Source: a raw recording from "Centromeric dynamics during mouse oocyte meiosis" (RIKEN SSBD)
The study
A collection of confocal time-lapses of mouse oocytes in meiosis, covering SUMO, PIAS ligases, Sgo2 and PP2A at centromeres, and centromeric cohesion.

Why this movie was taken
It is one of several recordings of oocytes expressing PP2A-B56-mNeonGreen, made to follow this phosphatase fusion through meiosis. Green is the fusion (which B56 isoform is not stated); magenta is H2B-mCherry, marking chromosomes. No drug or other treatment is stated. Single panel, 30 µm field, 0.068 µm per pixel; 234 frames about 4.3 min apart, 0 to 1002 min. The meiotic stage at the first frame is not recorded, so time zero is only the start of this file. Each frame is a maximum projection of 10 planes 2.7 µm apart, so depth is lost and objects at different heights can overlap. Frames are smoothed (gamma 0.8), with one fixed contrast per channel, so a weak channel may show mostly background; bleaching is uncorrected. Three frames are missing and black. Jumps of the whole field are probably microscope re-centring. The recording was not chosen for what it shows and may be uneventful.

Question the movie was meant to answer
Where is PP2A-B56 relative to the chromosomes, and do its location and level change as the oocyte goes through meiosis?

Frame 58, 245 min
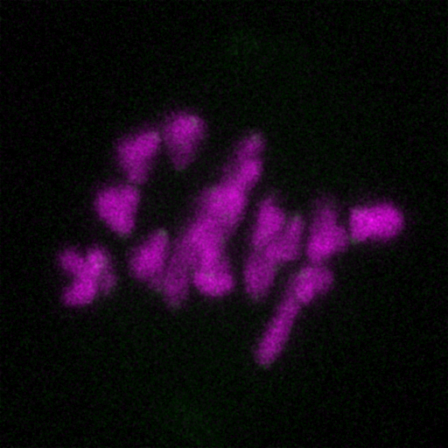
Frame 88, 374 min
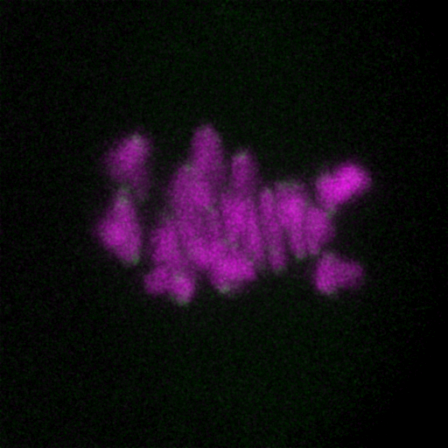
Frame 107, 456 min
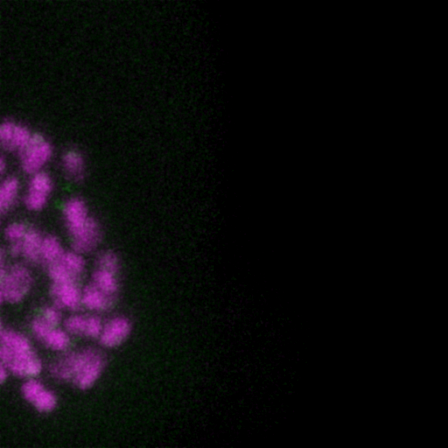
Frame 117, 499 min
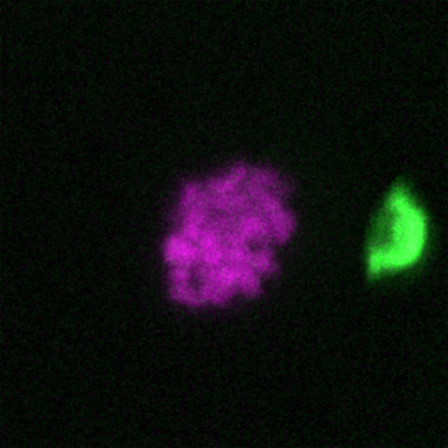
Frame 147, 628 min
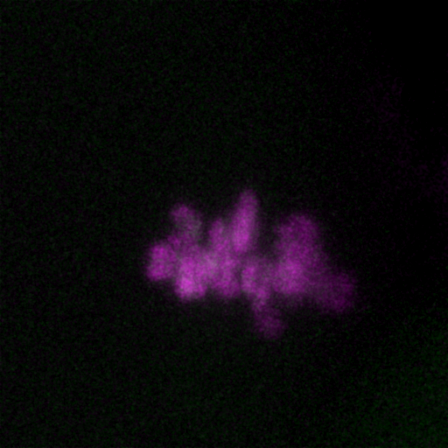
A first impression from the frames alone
PP2A-B56 leaves the bivalents at anaphase I and forms many midzone puncta that fuse into one very bright crescent. Seen: faint spots lie between chromosomes at 456 min, dozens of puncta at 460 min, one crescent by 473 min, about tenfold brighter by 482 min, then roughly constant in total while compacting. It is by far the strongest PP2A-B56 structure in the movie, much brighter than any chromosomal signal. Established: B56 binds the midzone motor KIF4A in mitotic cells (PMC7108865). Inference: separate microtubule-overlap bundles each load the phosphatase and are then gathered by the furrow. The continued gain after the puncta merge suggests active loading from the cytoplasm, not only regrouping of chromosomal signal. The background mentions only centromeres.

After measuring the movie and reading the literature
Phosphatase gathers between chromosomes as oocytes divide
In 3 of 3 mouse egg cells whose first meiotic division could be seen, a tagged phosphatase (PP2A-B56) thins out on the chromosomes and appears as dozens of dots between the two separating sets, which merge into one very bright plug; where the dots come from was not tested.

What cannot be tested here comes first: there is no microtubule or KIF4A marker, no tag-only control, no staining of the endogenous protein and no raw stack. The one loading test that could be run came out against continued loading in one oocyte (L12).

When a mouse oocyte divides for the first time, homologous chromosomes separate and half go to a polar body. PP2A-B56 is usually discussed here as the centromeric protector of cohesion. Before anaphase the fusion marks chromosomes, with brighter spots at their ends. Then, in 3 of 3 oocytes with a visible anaphase, dozens of dots appear off the chromosomes and merge into a bright plug. In the main movie off-chromosome spots go from 0-6 to 40 within one or two frames. Magenta there is low, so it is not bleed-through. A fourth movie, L5, cannot be scored.

The main movie views the division tilted. L12 shows it side-on: every strong spot lies in the gap, at 0.48-0.52 of the distance between the sets, within 1 µm SD. In the tilted L1, 86-91% lie in the gap. Maximum projection cannot create dots between the sets in such side views; it can distort their number and brightness.

The chromosomal green-to-magenta ratio falls by 64%, 56% and about 40% in L8, L1 and L12. Departure is therefore partial, and some centromeric spots remain.

Two of the first reader's statements do not stand as measured: 'tenfold' and 'roughly constant in total', because the plug is clipped and often cropped. The inference of active loading from cytoplasm is undecided. L12's band doubles, but it also shortens by half, and allowing for depth leaves no gain after frame 105; its dots are flat in frames 104-106. L1 dots brighten and the main structure jumps 110k to 712k at constant length, yet cropping and imaging depth are uncertain there.

The best explanation, by inference, is binding to midzone microtubule overlaps that the furrow gathers into the midbody. Kif4a, a B56 partner, is at the mouse oocyte midbody, but other partners exist.

The nearest paper I opened, PMC7787666, shows B56 on the central spindle in C. elegans oocyte anaphase I; the mitotic case is also known. What is left as new is the mouse oocyte, the discrete foci and the lasting plug. No mouse-oocyte report turned up, but the probable source paper (Ding et al. 2018) was unreadable and its Fig. S2B may show it. The finding is robust, attractive and mostly expected.

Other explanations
(a) Pure artefact (bleed-through, debris, saturation, display scaling): under 2%. Three oocytes, anaphase-locked, low magenta. Clipping spoils only the final brightness.
(b) Regrouping of phosphatase already released from chromosomes or collected early, without further loading: about 55%. For: L12 depth-corrected total flat after frame 105, flat L12 foci in 104-106, and L1 frames 101-102 flat in raw total (983k, 1012k) and falling after correction. Against: L8 rise in frames 111-113. Projections give no valid chromosome-to-midzone mass balance.
(c) Overexpression or tag artefact: 10-15%. For: introduced fusion, no tag-only control. Against: endogenously tagged B56 is on the central spindle in C. elegans oocytes.
(d) Cortex or contractile ring rather than midzone: under 5% for early foci, which lie across a disc between chromosomes in L1 and L12; the late plug may include ring material.
(e) Aggregates or dying polar body: under 2%; forms continuously from foci in 3 of 3.

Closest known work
PMC7787666 (opened, passages read): nearest. C. elegans oocytes, anaphase I: PP2A scaffold and both B56 paralogues (endogenous GFP tags) are on the central spindle between separating chromosomes, dependent on the BUB-1 LxxIxE motif. Same: B56, female meiosis I, chromosome-to-central-spindle shift, live. Left as new: mouse, discrete foci, and a bright plug that lasts (frames 111-127 in L8); the worm scaffold signal disappears by late anaphase I.
Bastos, Cundell, Barr 2014 J Cell Biol: KIF4A-PP2A-B56 at the mitotic central spindle; not opened, known through passages of PMC7108865 (opened). Mitotic cells.
PMC6065292 (opened, passages): Kif4a at midzone/midbody in mouse oocyte anaphase-telophase I; a candidate partner, not B56.
PMC12357305 (opened, passages): review; suggests B56 is redirected to KIF4A at the central spindle in anaphase. Mouse-oocyte passages returned give only centromere and kinetochore pools.
PMC7072534 (opened, passages): review of PP2A-B56 in mouse oocytes; no midzone localisation in passages returned.
PMC5432312 (opened, passages): mouse oocyte B55α, diffuse after GVBD; other B subunit.
PMC6398977 (opened, searched): B56 isoforms; midzone only in references.
PMC10979585 (abstract only): KIFC3 moves from centromeres to midbody in mouse oocytes.

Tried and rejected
Total midzone signal over time in the main movie: clipping, edge contact, black frame 116. First chromosome masks included midbody pixels after frame 111 and gave false rises; replaced by a magenta-dominant mask. A low L1 spot threshold gave hundreds of noise peaks. The L12 band gain, which I first read as evidence of cytoplasmic loading, was withdrawn after the depth test. Matching foci number to 20 bivalents: not attempted; counts are threshold-dependent (19-67) and overlap in projection. Chromosome-to-midzone mass balance: invalid on maximum projections. L1 axial spread (SD 5-6 µm) is not a thickness: tilted disc, cropped sets, some peaks outside the gap. L5: not scorable.

